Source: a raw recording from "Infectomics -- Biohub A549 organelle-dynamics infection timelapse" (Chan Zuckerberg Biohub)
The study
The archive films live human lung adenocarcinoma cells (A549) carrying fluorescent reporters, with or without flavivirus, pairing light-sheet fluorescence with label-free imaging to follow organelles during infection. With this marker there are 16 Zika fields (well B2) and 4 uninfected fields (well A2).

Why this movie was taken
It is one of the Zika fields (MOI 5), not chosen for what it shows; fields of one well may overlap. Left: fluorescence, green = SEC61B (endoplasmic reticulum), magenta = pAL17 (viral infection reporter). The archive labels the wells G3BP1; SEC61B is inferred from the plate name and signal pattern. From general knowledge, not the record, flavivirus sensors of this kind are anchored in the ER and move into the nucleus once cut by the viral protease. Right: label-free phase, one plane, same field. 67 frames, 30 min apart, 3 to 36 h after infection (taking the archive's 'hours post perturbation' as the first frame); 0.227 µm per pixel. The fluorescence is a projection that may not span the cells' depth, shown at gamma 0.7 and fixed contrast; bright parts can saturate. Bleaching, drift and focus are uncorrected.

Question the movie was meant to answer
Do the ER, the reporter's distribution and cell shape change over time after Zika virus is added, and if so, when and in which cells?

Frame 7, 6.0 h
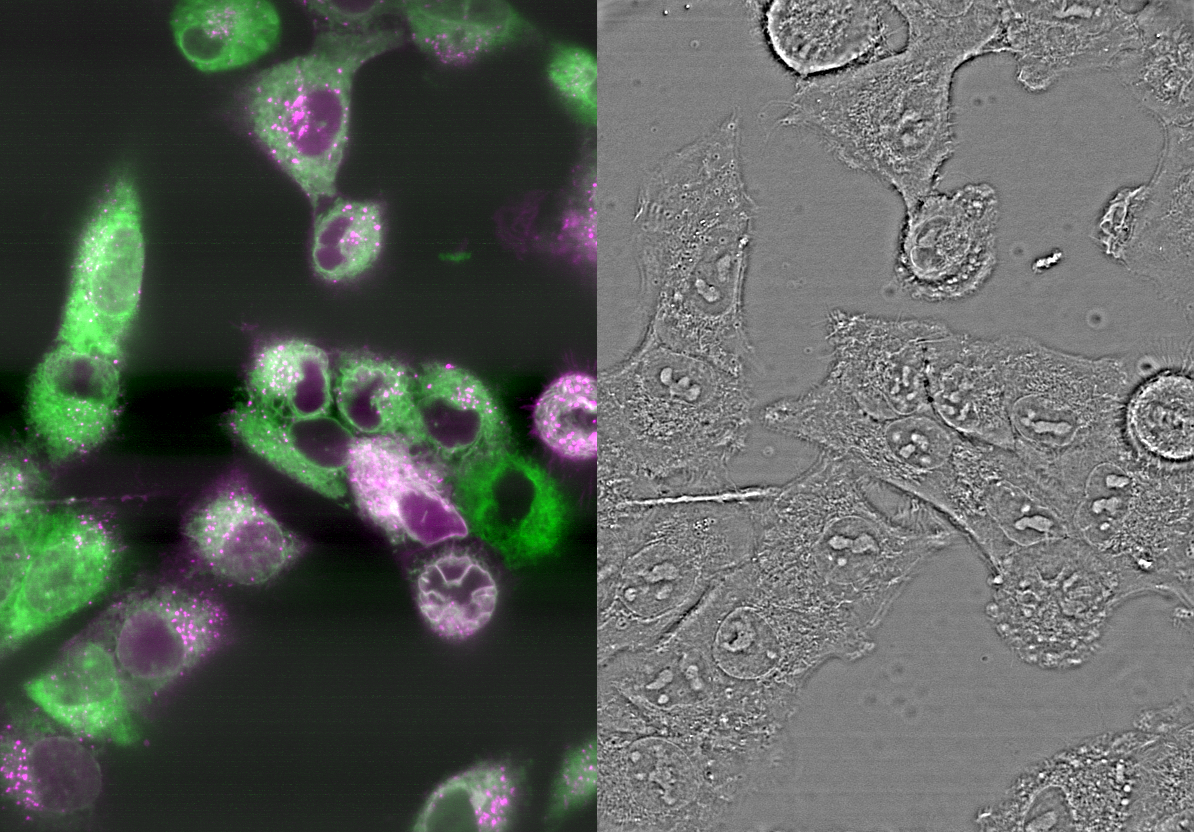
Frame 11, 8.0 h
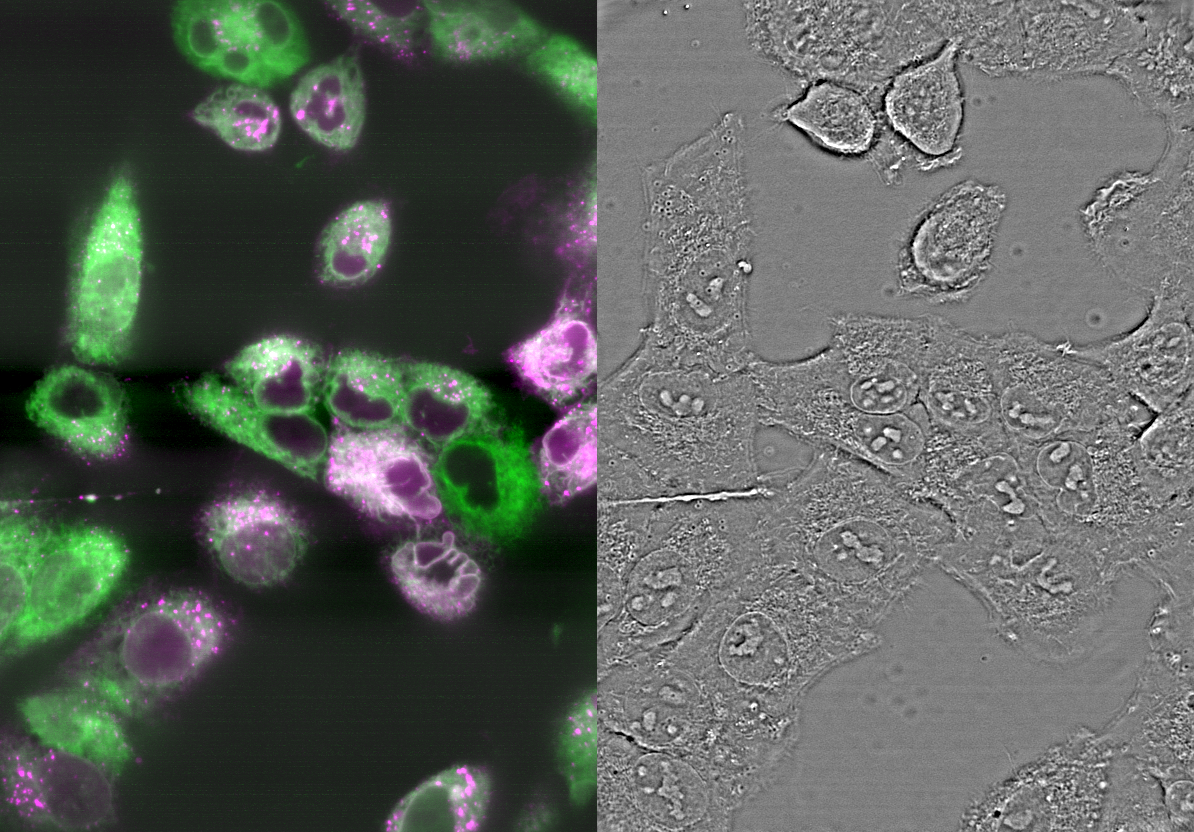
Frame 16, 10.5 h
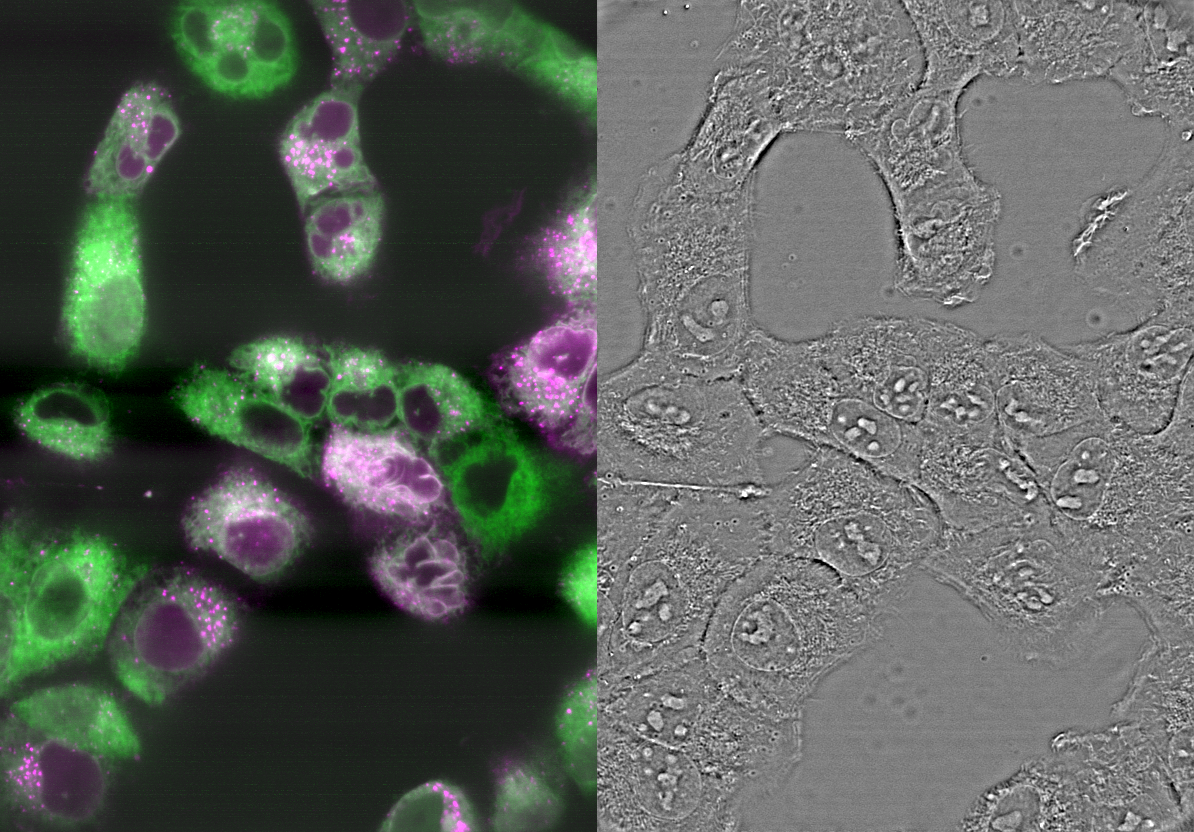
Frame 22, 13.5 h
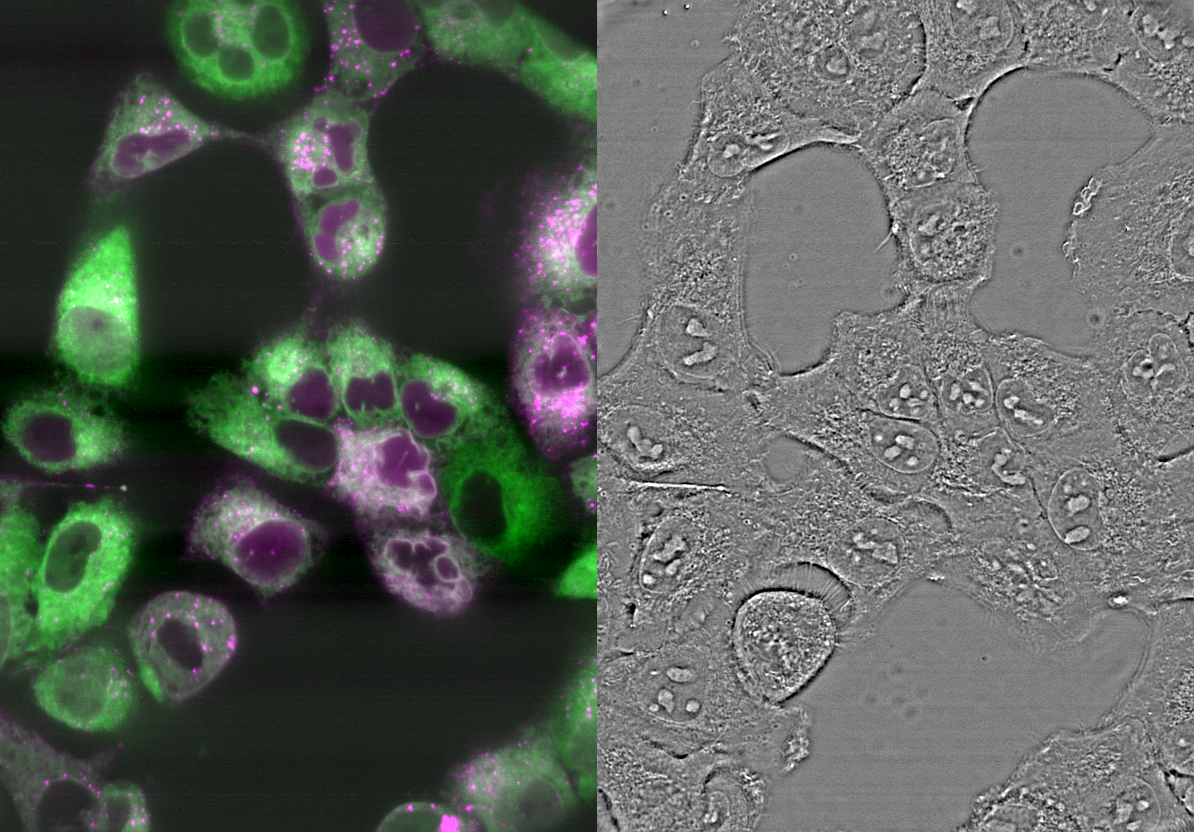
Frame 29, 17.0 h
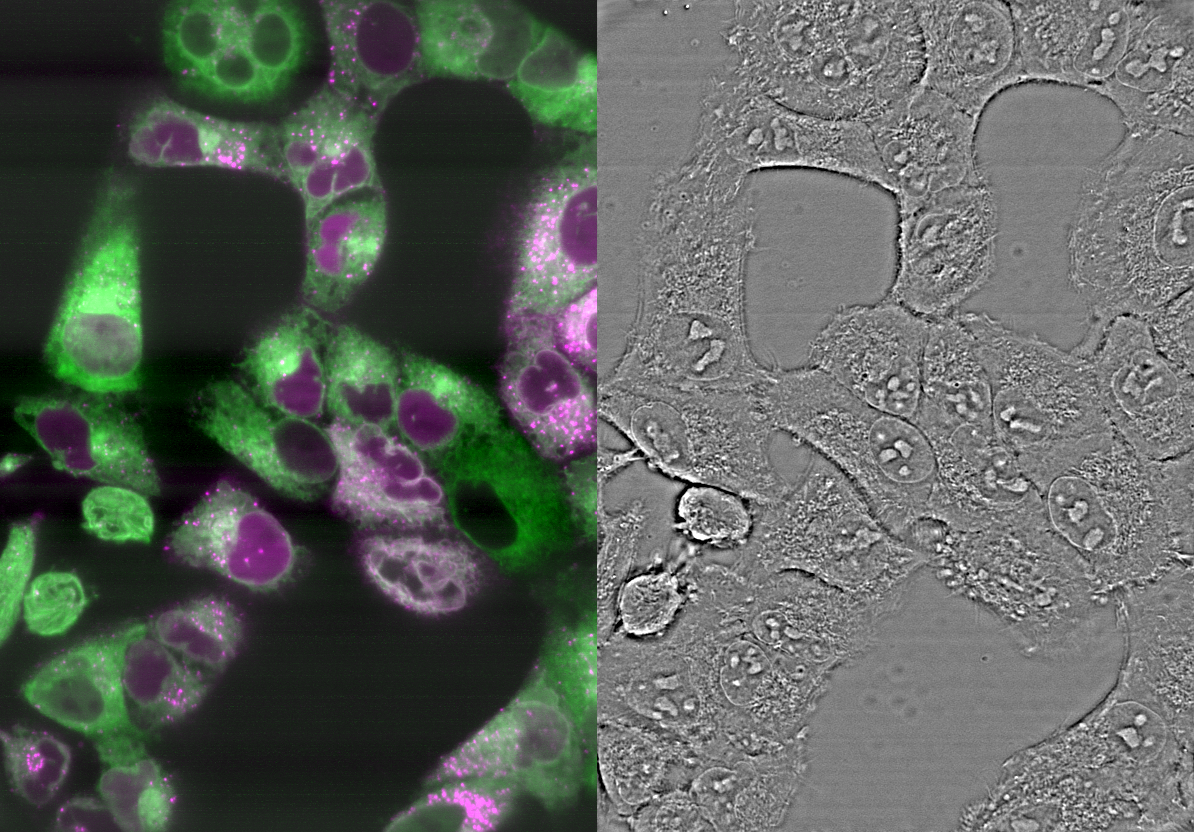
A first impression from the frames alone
Apparent sister cells gather an ER body almost together, although their nuclear reporter rises about 10 h apart. Followed through the sheets, the two daughters of the tapered cell appear to become the upper-left and upper-middle cluster cells. The notes never linked them. The notes put the nuclear pAL17 rise near 12 h in one and near 22 h in the other, yet both condense SEC61B into a small bright juxtanuclear body at about 20 to 21 h, roughly 16 h after their shared division. Inference: the compact body may follow a clock set by division, such as centrosome or Golgi state, rather than protease activity. Alternatively, an infection entering around the mother's division was shared and one sister's sensor reports late. The bodies then behave differently: the upper-left one disperses by about 22.5 h, while the upper-middle one disperses by 26 h and re-forms by 31 h.

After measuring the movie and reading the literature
Infected sister cells' ER bodies are not synchronised
Two cells born from one division in a Zika-treated culture both packed their endoplasmic reticulum into a bright spot beside the nucleus, but hours apart and no closer in time than unrelated neighbours, and dividing uninfected cells made no such spot, so a clock started by division is unlikely to explain it.

Tests that cannot be run come first: there is no viral, centrosome or Golgi label, and no depth stack, so cause is inferred. What can be tested is timing.

The sisterhood is real. The tapered cell rounds, divides by 4.5 h, and its daughters become the upper-left and upper-middle cluster cells.

The claimed synchrony is not. The upper-left cell's ER body leads its sister's at 11 of 11 thresholds, by 2-8.5 h (3 h at three-fold, 15 against 18 h). It also leads in nuclear-to-perinuclear reporter at 11 of 11 thresholds, by 3-7 h; raw nuclear levels give 1 or 8.5 h, never 10. Green-only frames show the stagger directly; at 20-21 h one body is shrinking while the other is new.

A division clock fails four checks. The non-sister upper-right neighbour crosses three-fold in the same frame as the upper-left cell. Sister lags (3.0 and 4.5 h) are not clearly shorter than the unrelated median (4.5 h, 13 pairs), though two sister pairs give little power. Division-to-body intervals run from about 4 to 13.5 h. None of 6 uninfected daughters, from 3 divisions in 2 movies, formed a compact body over 12-17 h (by eye). Of two further Zika pairs examined, neither repeats the pattern; the measured one has matched reporters and bodies 3 h apart.

Some results go against my own reading, that each cell condenses its ER on its own infection timetable. At fixed thresholds the sisters' body lag is shorter than their reporter lag. The body precedes the reporter in five followed cells but follows it in two; one cell never holds three-fold. In Zika fields 6-38% of nuclei without reporter excess also exceed three-fold, by a crude automatic measure with early false positives. So the reporter is not a tight predictor of the body.

Display limits matter. Green nearly saturates in the upper-left cell, part of each rise is a falling ring signal, and the projection may omit depth. These could shift onsets by hours at some thresholds; they do not reverse the order, and nuclear area stays nearly constant.

The nearest paper opened, PMC10754076, already reports Zika gathering ER into perinuclear compartments from about 16 h. Tethered protease reporters are established in A549 (PMC5850402) and beside an ER marker (PMC9640912). The record reports no result. What is left is a negative about sister timing and one cell whose body disperses at about 26 h and re-forms at 30-31 h.

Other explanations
(a) Division clock (first reader): about 3%. For: both daughters form bodies. Against: 2-8.5 h stagger, intervals of 4-13.5 h, bodies without division, 0 of 6 control daughters. A clock acting only in infected cells is not excluded by the controls alone.

(b) Infection shared through the mother, with one sister's sensor late: about 10%. For: UM's body (18 h) precedes its ratio of 1 (22.5 h) by 4.5 h vs 1.5 h in UL. Against: UM is late in ER too. Untestable here without virus labels.

(c) Local neighbourhood influence: about 7%. For: adjacent UL, UR and UM cross 3x within 3 h. Against: other touching cells do not follow. Not tested statistically.

(d) Projection, cell rounding or baseline effect: about 5% for the stagger. For: part of the rising ratio is a falling ring signal (UM ring 34.8 to 24.9 between 14 and 20 h), green saturates, and the projection may miss depth. Against: UM's peak itself rises 67.6 to 98.4 while nuclear area changes little, and bodies are visible in unscaled frames.

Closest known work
PMC10754076 (opened), nearest: ZIKV gathers host ER into perinuclear main replication compartments; clusters seen by 16-20 hpi, >80% of infected cells at 32 hpi (HeLa, SIM). Same: live perinuclear ER condensation at similar times. Different: cell line, marker, resolution; no sister pairs, dispersal or re-formation of the main body in the passages read. Left as new: only the sister-timing comparison (a negative) and one cell's dispersal and re-formation. Captions of its Figures 2-3 suggest the same condensation.

PMC9640912 (opened): ER-anchored NLS reporter plus ER marker, DENV in U2OS; nuclear entry from about 8 hpi. Same reporter logic; other virus and cells.

PMC5850402 (opened): A549, ZIKV NS2B-NS3 reporter; nuclear entry in individual cells from 9.5 h. Same cells and reporter type; different marker set and no ER-body timing in the passages read.

PMC7708840 (abstract only): ZIKV-induced dense central ER matrix by 3D super-resolution.

PMC5671993 (abstract only): HSV-1 gene-expression onset varies by more than 3 h between cells; other virus, but such spread is ordinary.

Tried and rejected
First peak/median measure: neighbours' bodies and background leaked in; replaced by segmented nuclei with a local ring. LL then dropped: its value is high although green frames show only a diffuse patch. SL's early crossing (10.5 h at 3x) is soft, its ER being dense from the start.

Whole-field blob counter: missed plainly visible bodies and flagged specks, so its counts prove nothing.

Automatic per-nucleus ratio: coarse field check only; early windows give up to 20% above 3 in one Zika field and 10% in one control.

Peak time as onset: dropped because green is near saturation.

B_2_003000: a dividing pair has bright juxtanuclear ER soon after division; not measured, not counted.

Not run, for lack of data or labels: virus label, centrosome marker, depth stack, the 11 unopened Zika fields.

